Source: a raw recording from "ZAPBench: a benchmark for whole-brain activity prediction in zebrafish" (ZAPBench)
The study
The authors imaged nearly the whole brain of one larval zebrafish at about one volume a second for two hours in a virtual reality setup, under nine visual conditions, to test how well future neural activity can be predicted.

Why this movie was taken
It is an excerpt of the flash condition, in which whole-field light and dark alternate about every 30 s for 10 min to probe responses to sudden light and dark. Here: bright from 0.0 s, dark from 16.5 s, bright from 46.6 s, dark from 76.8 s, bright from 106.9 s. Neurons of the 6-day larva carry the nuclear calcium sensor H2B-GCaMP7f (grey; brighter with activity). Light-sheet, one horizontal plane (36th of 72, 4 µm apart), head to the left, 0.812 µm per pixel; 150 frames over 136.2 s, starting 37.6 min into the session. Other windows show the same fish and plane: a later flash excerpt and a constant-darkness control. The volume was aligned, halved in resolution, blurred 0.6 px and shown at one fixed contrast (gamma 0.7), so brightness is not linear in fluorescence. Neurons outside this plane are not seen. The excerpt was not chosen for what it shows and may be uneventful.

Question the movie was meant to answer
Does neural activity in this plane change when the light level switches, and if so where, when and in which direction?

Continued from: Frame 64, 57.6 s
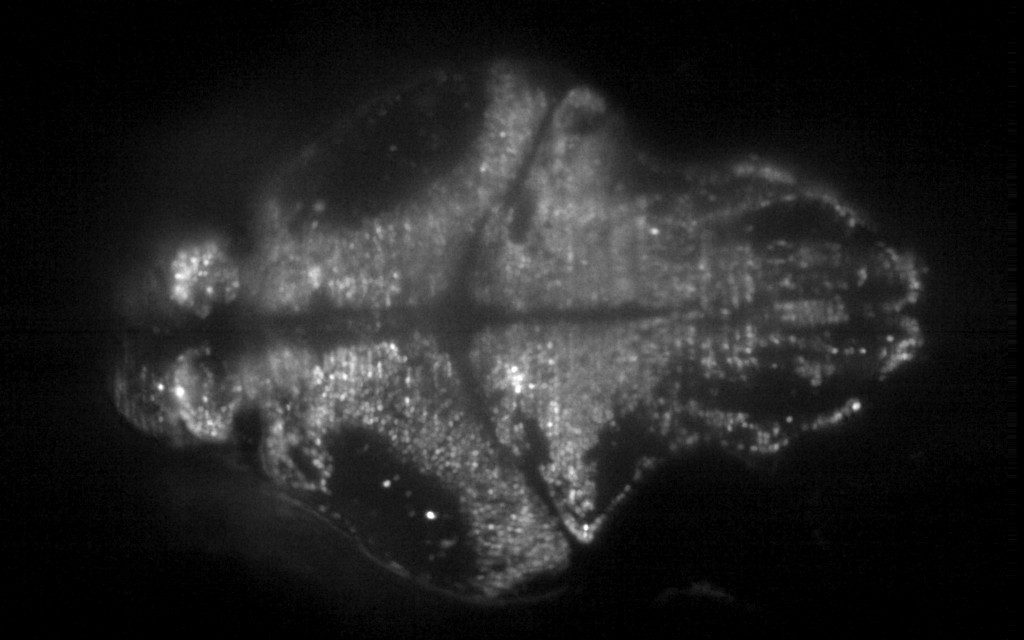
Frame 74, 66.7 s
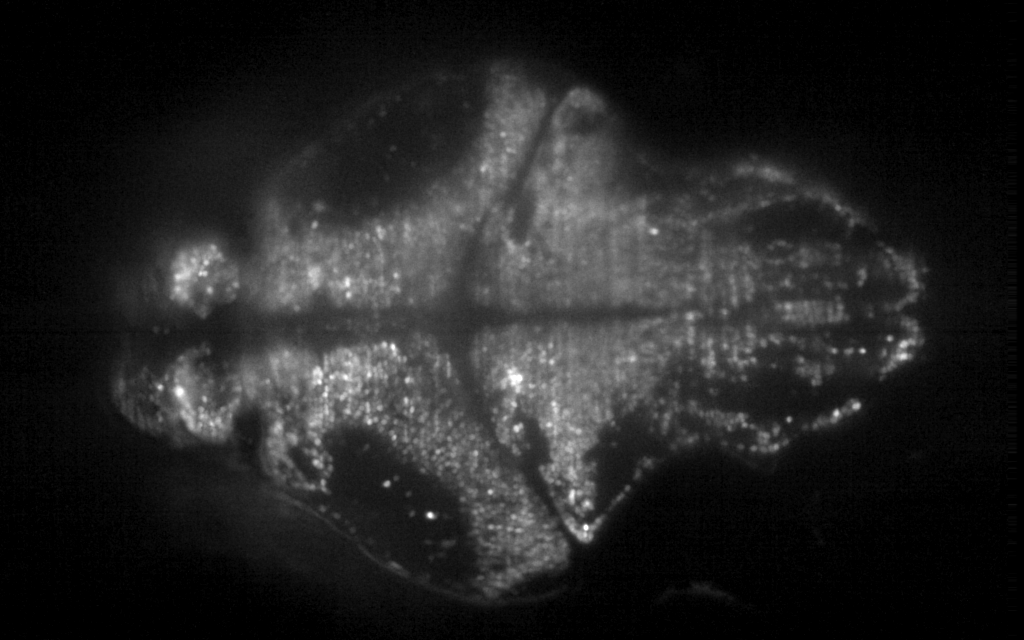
About 20 s into the light, the tectum's ON response is relaxing. The more rostral of the two neuropil neurons excited at light onset loses nuclear calcium gradually and the brighter one dims modestly, so their response is prolonged but not fixed for the whole bright phase. Slow indicator decay means firing may have dropped earlier. The less-resolved habenula weakens along its outer, forward part and the forward spot beside the better-resolved habenula fades, both as expected if responses to the light switch adapt slowly.

A separate event appears in the less-resolved tectum: from about 65.8 s a broad patch of periventricular neurons in its rostral and middle part brightens together, peaking near 67 s. With no light change this is probably spontaneous; in other work tectal neurons are spontaneously active in spatially organised groups (PMC6021757).

The hindbrain group behind the cerebellar cleft stays active on one side, but the patch contracts to a compact core as its outlying cells dim. After more than 13 s this probably reflects continued firing in the core, not just decay of one burst. A pair of neurons just lateral to it starts to brighten by 66 s.

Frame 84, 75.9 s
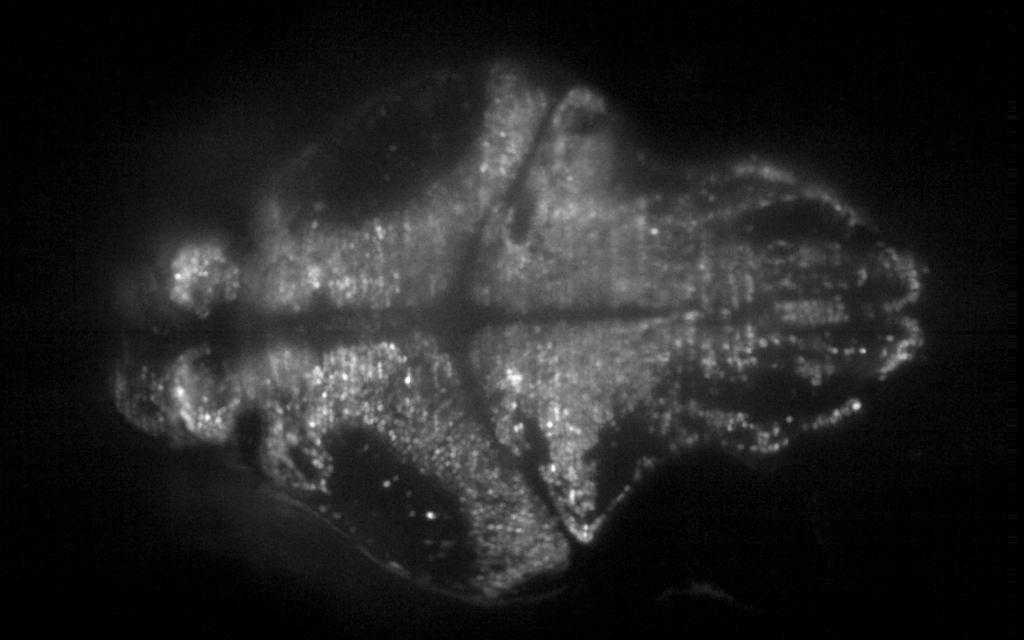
The hindbrain's one-sided activity narrows late in the light phase, while cells lateral to it take turns firing. Behind the cerebellar cleft the outlying neurons have been losing nuclear calcium since about 60 s, but the core has lost only a little by 75.9 s, so some firing probably continues there. The small pair just lateral to it peaks near 69 s and then fades. From about 71 s, a few neurons still farther lateral strengthen and remain bright, as cells at the lateral tip weaken. Neighbours hold position, so this sequence probably reflects spontaneous or motor-related recruitment; with behaviour unseen and light constant, neither can be confirmed.

In the better-resolved tectum, one periventricular nucleus near the midline brightens by 68.6 s and stays bright, while the brightest neuropil neuron still persists. The collective rise in the less-resolved tectum dies away within about 6 s, as expected of a brief event smoothed by slow indicator decay. Single cells in the better-resolved habenula move in opposite directions. Darkness will therefore begin on an active, shifting baseline.

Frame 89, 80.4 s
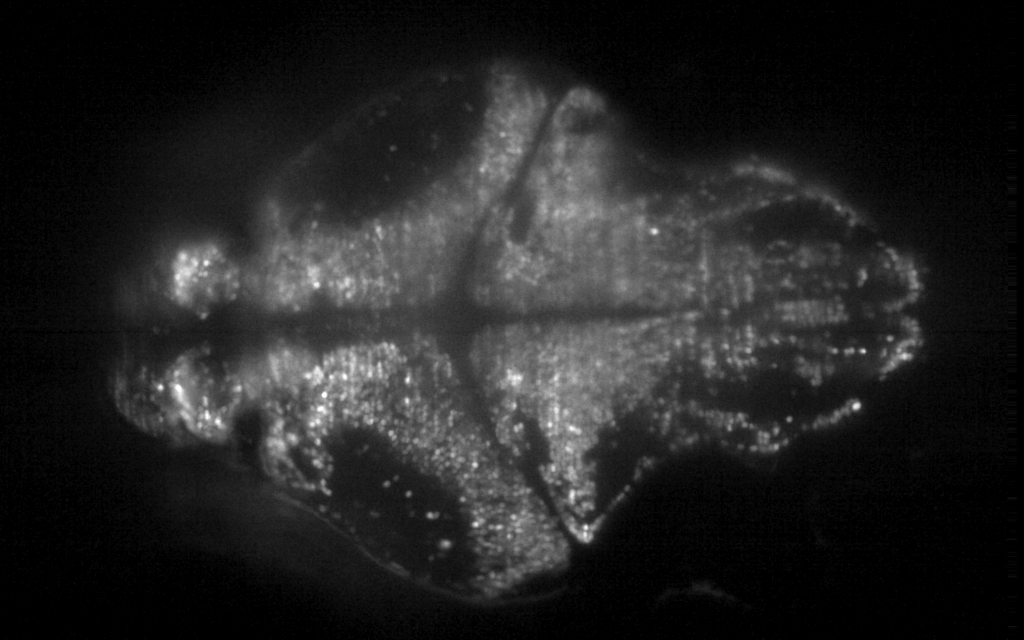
The tectum repeats its OFF response at the second switch to dark, making a coincidental event at the first switch less likely. By 77.7 s, about 1 s after light loss, caudolateral periventricular neurons gain nuclear calcium, clearest in the better-resolved lobe, with the same cells tending to lead as before. Several rostral neurons bordering the neuropil strengthen over the next seconds, and the probable pretectal patch in front of the tectum climbs steadily, again by about as much as after the first switch.

Neuropil cells change in opposite directions. The persistent ON-responsive neuron dims, while its caudal partner rises only weakly, to a small fraction of its first dark response. The large caudal neuropil cell, which faded in light, climbs from 77.7 s, consistent with OFF drive or release from inhibition.

The less-resolved habenula brightens more weakly than at the first two switches, and the outer spots and forward forebrain spot on the better-resolved side rise over several seconds. In the hindbrain, lateral cells fade while the group across the midline from the active cluster brightens slowly; this could reflect a shift in turning-related activity, but behaviour is unseen.

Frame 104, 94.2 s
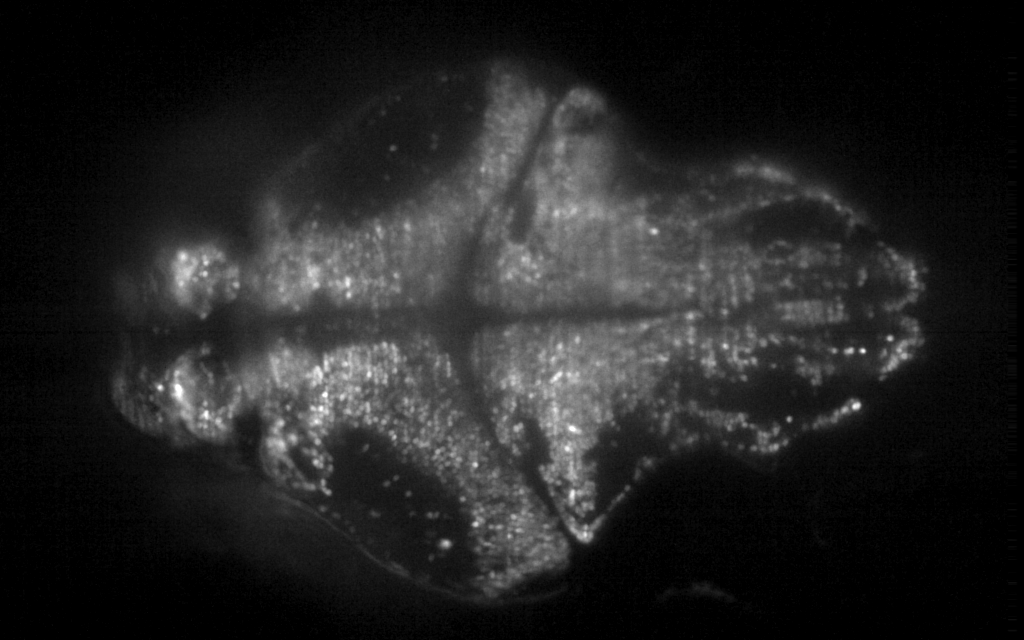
About 17 s into the second dark phase, the tectum's OFF burst has largely relaxed, but a sustained part remains. Many caudolateral periventricular neurons lose nuclear calcium, as do several neuropil cells including the side-by-side pair. The large caudal neuropil cell, a caudolateral periventricular neuron and the probable pretectal patch instead stay raised, as they did through much of the first dark phase. Retinal OFF drive therefore seems to leave both a transient and a persistent trace.

In the better-resolved hindbrain, the once-active cluster behind the cleft loses its core signal from about 82 s and sinks toward its surroundings. One neuron at its edge brightens from about 82 s, peaks near 84 s and decays slowly. An elongated profile nearer the midline, perhaps adjacent nuclei, has been climbing since before the switch and brightens further after 90 s. The group across the midline stays modestly bright. Together these fit a slow left-right shift, but do not prove one; they are too gradual for a direct luminance volley.

Both habenulae lose signal, which fits adaptation after the switch.

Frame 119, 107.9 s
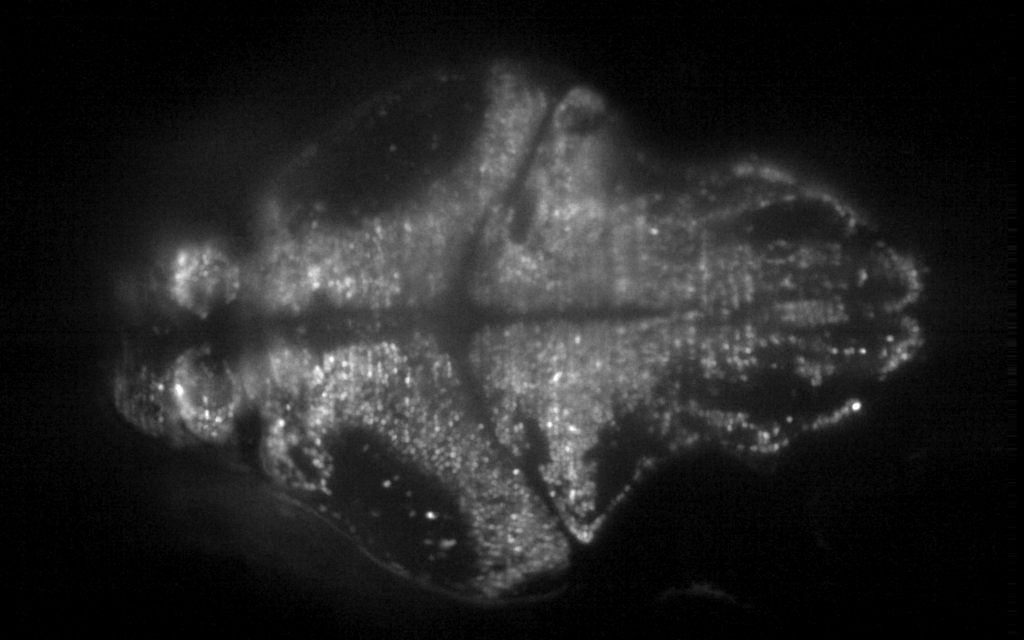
The tectum repeats its ON response at the second return of light. Through 106.0 s, late in darkness, its neurons hold a fluctuating baseline with no coordinated event. By 107.9 s, about 1 s after light onset, the same two neuropil positions that responded at 47.5 s gain nuclear calcium sharply: the rostral cell of the side-by-side pair and one more rostral. Scattered caudolateral periventricular neurons rise with them, including a nucleus near the cleft that lights up strongly. The large caudal neuropil cell and a bright caudolateral neuron, both raised in darkness, dim, again fitting OFF preference or inhibition by light. Opposite changes among cells that hold position argue against a depth shift, and the repetition makes chance firing unlikely.

The less-resolved habenula, which had sunk through late darkness, also steps up by 107.9 s, its fourth rise at four switches, so luminance change in either direction probably drives it. In the hindbrain, the elongated profile stays bright across the switch and the group across the midline remains raised, with no coordinated response yet.

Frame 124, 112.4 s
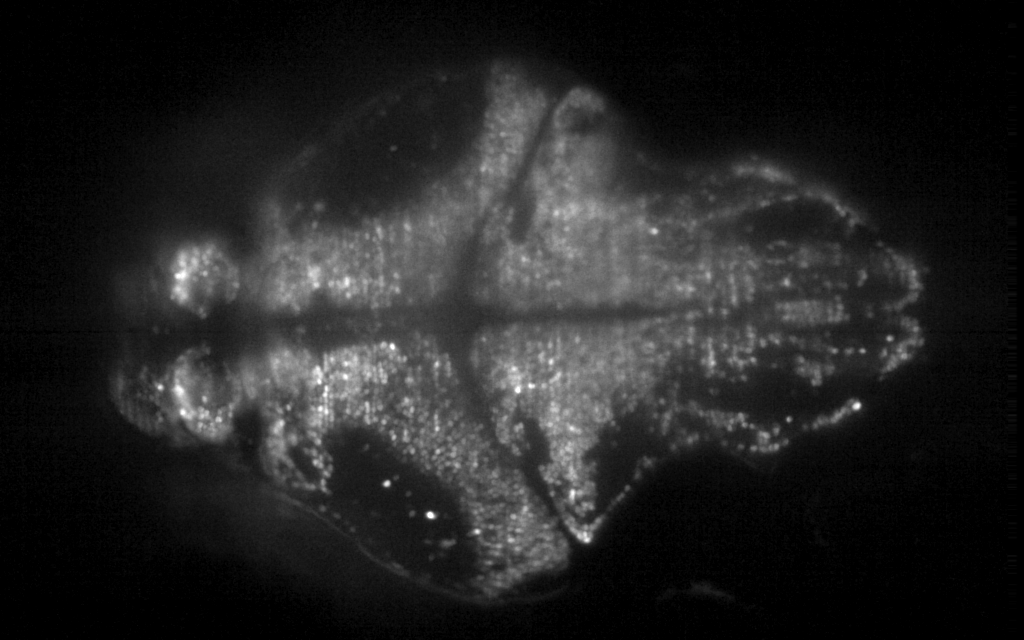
The hindbrain becomes active again on both sides within about 2-4 s of light onset. The group behind the cerebellar cleft, on the better-resolved side, rises clearly by 110.6 s, led by a neuron at its lateral edge, and is still climbing at 112.4 s. Across the midline, anterior hindbrain cells brighten from about 109 s and the row of middle hindbrain neurons peaks at 110.6 s. The same crossed pattern appeared 4-6 s after the previous light onset. This repetition makes a delayed light-linked response likelier than chance firing, but two onsets cannot settle it. The variable delay suggests intervening circuitry or a light-evoked turn or swim; behaviour is unseen. Meanwhile the elongated profile near the midline and the matching group across the midline dim, again consistent with a left-right shift.

In the tectum, both ON-responsive neuropil neurons brighten further, while the large caudal cell weakens. The periventricular nucleus near the cleft has faded by 112.4 s, so its activity was brief. The less-resolved habenula keeps gaining signal, and the forward forebrain spot climbs from about 109 s; since both also rose at dark switches, they seem to follow change rather than light.

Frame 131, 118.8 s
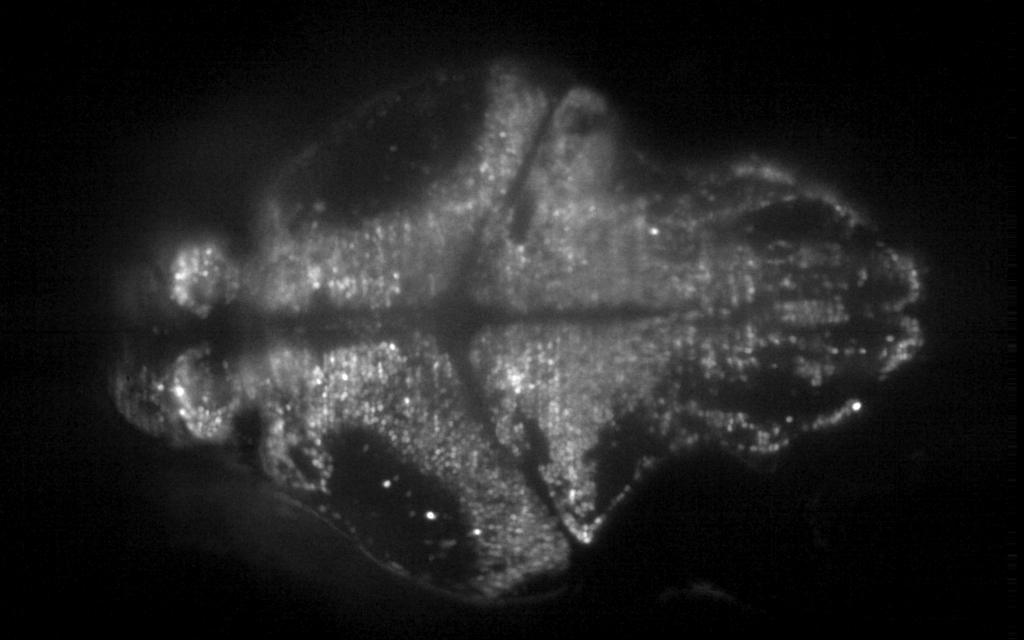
The hindbrain group behind the cerebellar cleft keeps its one-sided activity but redistributes it among its cells. More of its neurons gain nuclear calcium through about 115-117 s, filling the patch as they did after the previous light onset. The neuron at its lateral edge that led the rise has started to dim by 118.8 s while the core stays bright. Across the midline, the row of middle hindbrain neurons fires a second time, peaking near 116 s, while the group matching the active one stays low. This strengthens the case for a delayed, sustained response to light, although turning-related activity remains possible.

In the tectum, both ON-responsive neuropil neurons remain bright about 12 s into light. A different cell, at the border between neuropil and the caudal periventricular band, climbs from about 111 s and stays bright; it was also bright early in the first light phase, so it may be another, less reliable ON cell. From 117 s a local group of periventricular neurons near the cleft in the less-resolved lobe brightens together, probably spontaneously. The forward forebrain spot remains bright.

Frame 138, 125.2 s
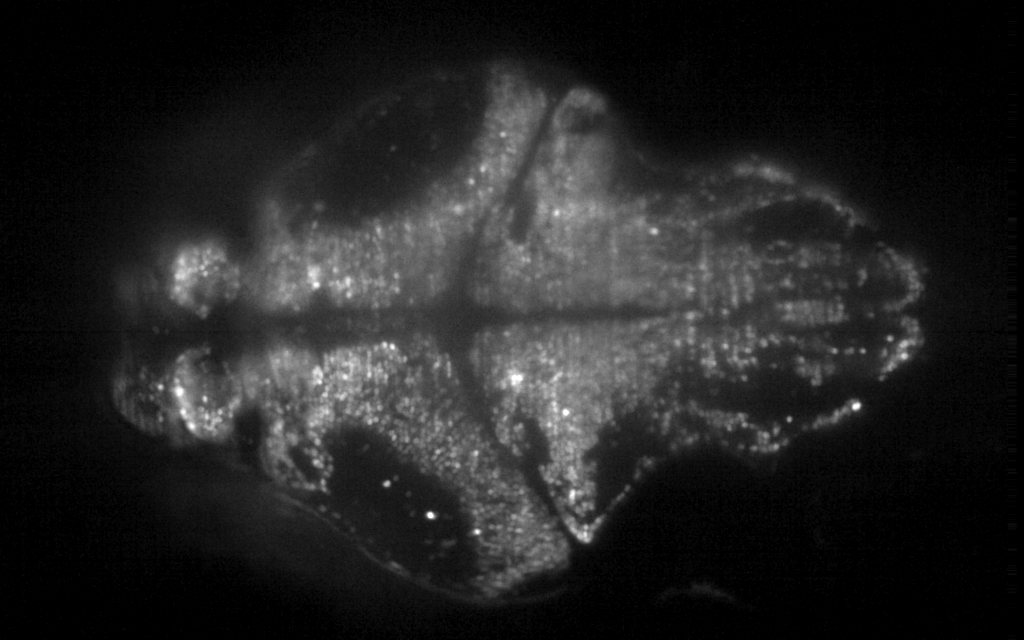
The hindbrain group behind the cerebellar cleft narrows its one-sided activity to a few core cells about 16-18 s into the light. Its outlying neurons lose nuclear calcium from about 120.7 s, while the core is brighter by 122.5 s and stays so. A similar contraction came about 20 s into the previous light phase, so both the delayed rise and this later narrowing have now repeated. Gain in the core while its neighbours dim points to continued firing rather than slow indicator decay alone. Recurrent excitation could sustain it, but so could turning-related drive.

A neuron caudolateral to the group switches on between 120.7 and 122.5 s and remains bright. Across the midline, the anterior and middle hindbrain cells that fired after light onset fade, and the group matching the active one stays low.

In the tectum, both ON-responsive neuropil neurons remain bright, supporting a prolonged response, while an isolated bright periventricular nucleus fades. The habenulae diverge: the less-resolved one loses signal in its outer part, as if adapting to the switch, while a part of the better-resolved one climbs from about 117 s, too slowly to be an onset response.

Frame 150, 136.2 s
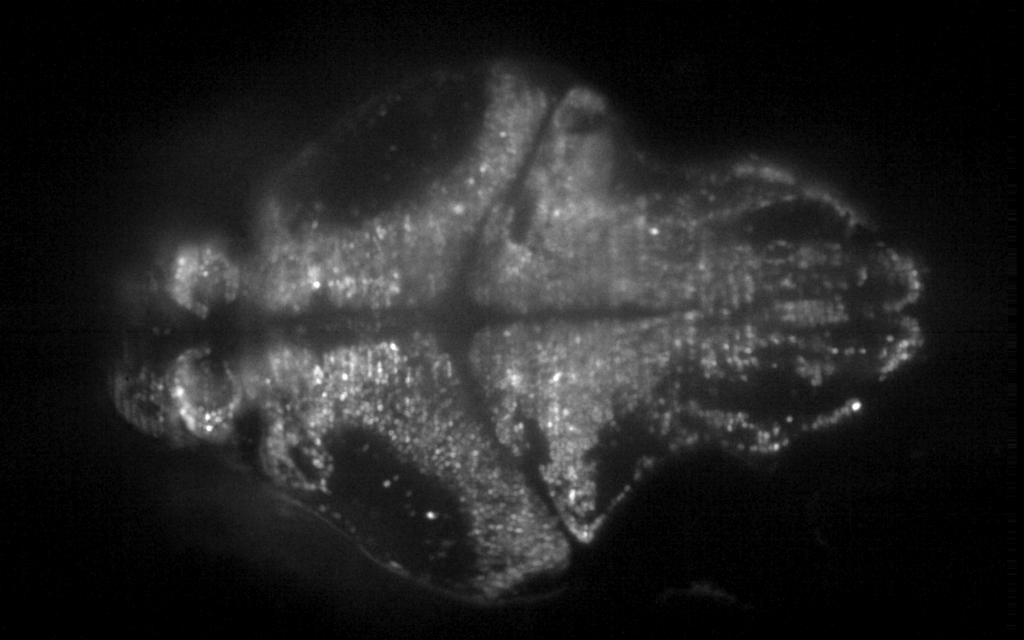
The hindbrain's one-sided activity ends and appears to pass across the midline while the light is still on. The group behind the cerebellar cleft, on the better-resolved side, loses nuclear calcium in stages: its outlying cells fade to about 130 s, the core mainly after 132 s. The caudolateral neuron recruited earlier weakens from about 130 s. An elongated profile just caudal to the group, the one that grew bright through the second dark phase, climbs from about 124 s and is bright by 131 s. The matching group across the midline brightens from 132.5 s and plateaus at 134.4 s.

This handover begins before any light change, so the group's repeated rises after light onset may reflect a slow left-right alternation locked to the flash cycle rather than a simple delayed response. In other work, uniform light-dark cycles can entrain a self-oscillating hindbrain circuit (PMC5608914). Turning-related activity fits too, but behaviour is unseen.

In the tectum, both ON-responsive neuropil neurons dim, the rostral one more, about 29 s into light, so their ON response is prolonged but relaxing. The cell at the caudal neuropil border that rose after light onset also fades from about 125 s.

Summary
Retinal ON and OFF pathways, known from other work, carry light changes to the tectum, where H2B-GCaMP7f reports slow nuclear calcium. In this larva, light loss at 16.5 and 76.8 s excited caudolateral periventricular neurons within about a second (17.4, 77.7 s), clearest in the better-resolved lobe. Most relaxed within 10-15 s, but some tectal cells, including a large caudal neuropil cell, and a patch in front of the tectum, probably pretectum, stayed raised for much of each dark phase. Light return at 46.6 and 106.9 s excited other periventricular cells in the same region and two neuropil neurons (47.5, 107.9 s), which stayed active through most of each bright phase but were dimming by 66.7 and 136.2 s.

The less-resolved habenula brightened at all four switches. The hindbrain followed a slower course: a group behind the cerebellar cleft rose about 4-6 s after each light onset, narrowed to a core and faded in darkness, while its counterpart across the midline did the reverse. Hindbrain activity could be motor-related, but behaviour was not shown.

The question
Yes. At dark, caudolateral tectal neurons rise (17.4, 77.7 s): of 67 resolved nuclei there, 17 rose at both dark switches and 9 at both light switches, and cells that rose at dark tended not to rise at light. The probable pretectal patch rises at dark and falls at light. ON neuropil cells do the opposite, being bright at 57.6 s and dim at 94.2 s. The less-resolved habenula rises in both directions, by roughly 5-10% within about 4 s, as expected from thalamic input that signals light ON and OFF (PMC5670518). These directions repeat in the later flash excerpt, apart from weaker rises in some cells and in the opposite tectal lobe, and none appears in the constant-darkness control at matching times. Some cells fall as others rise, so there is no uniform shift. The hindbrain's slow changes follow the flash cycle in both flash excerpts and are absent in the control, but direct light drive, an entrained rhythm and movement cannot be separated. The evidence is one plane in one fish, with one side poorly resolved.

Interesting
1. Neighbouring neuropil neurons prefer opposite light levels: one of the pair is bright at 57.6 s, its partner at 26.5 s. They could receive separate ON and OFF inputs, or inhibit each other. I am confident of the ON cell, which repeats at every light onset here and in the later flash excerpt; less so of the partner, whose strong dark response at 17-26 s shrank to a small fraction at the second dark switch, as if it habituated. Many flashes, transmitter labelling and single-cell ablation would test this.

2. The hindbrain groups behind the cleft trade activity across the midline about once per 60 s flash cycle, with one side bright at 57.6 s and the other relatively brighter at 94.2 s. They are strongly anticorrelated in both flash excerpts but not in constant darkness. This resembles a hindbrain oscillator that uniform light-dark cycles can entrain (PMC5608914), yet that circuit free-runs near 20 s and in that study cycled twice per 60 s stimulus, so identity is uncertain. My confidence in flash locking is moderate, although in the later excerpt one rise began some 8 s before light. Flashes of other periods with recorded fictive turning would test entrainment.

3. Middle hindbrain neurons on the opposite side fire together a few seconds after each light onset (53.0 s, then 110.6 and 116.1 s), as the group behind the cleft rises. The later flash excerpt repeats this, with one extra event in darkness, and the control shows none. A light-evoked turn or swim is my best guess, with low confidence because tail activity is not shown. Aligning these events with recorded motor output would decide.

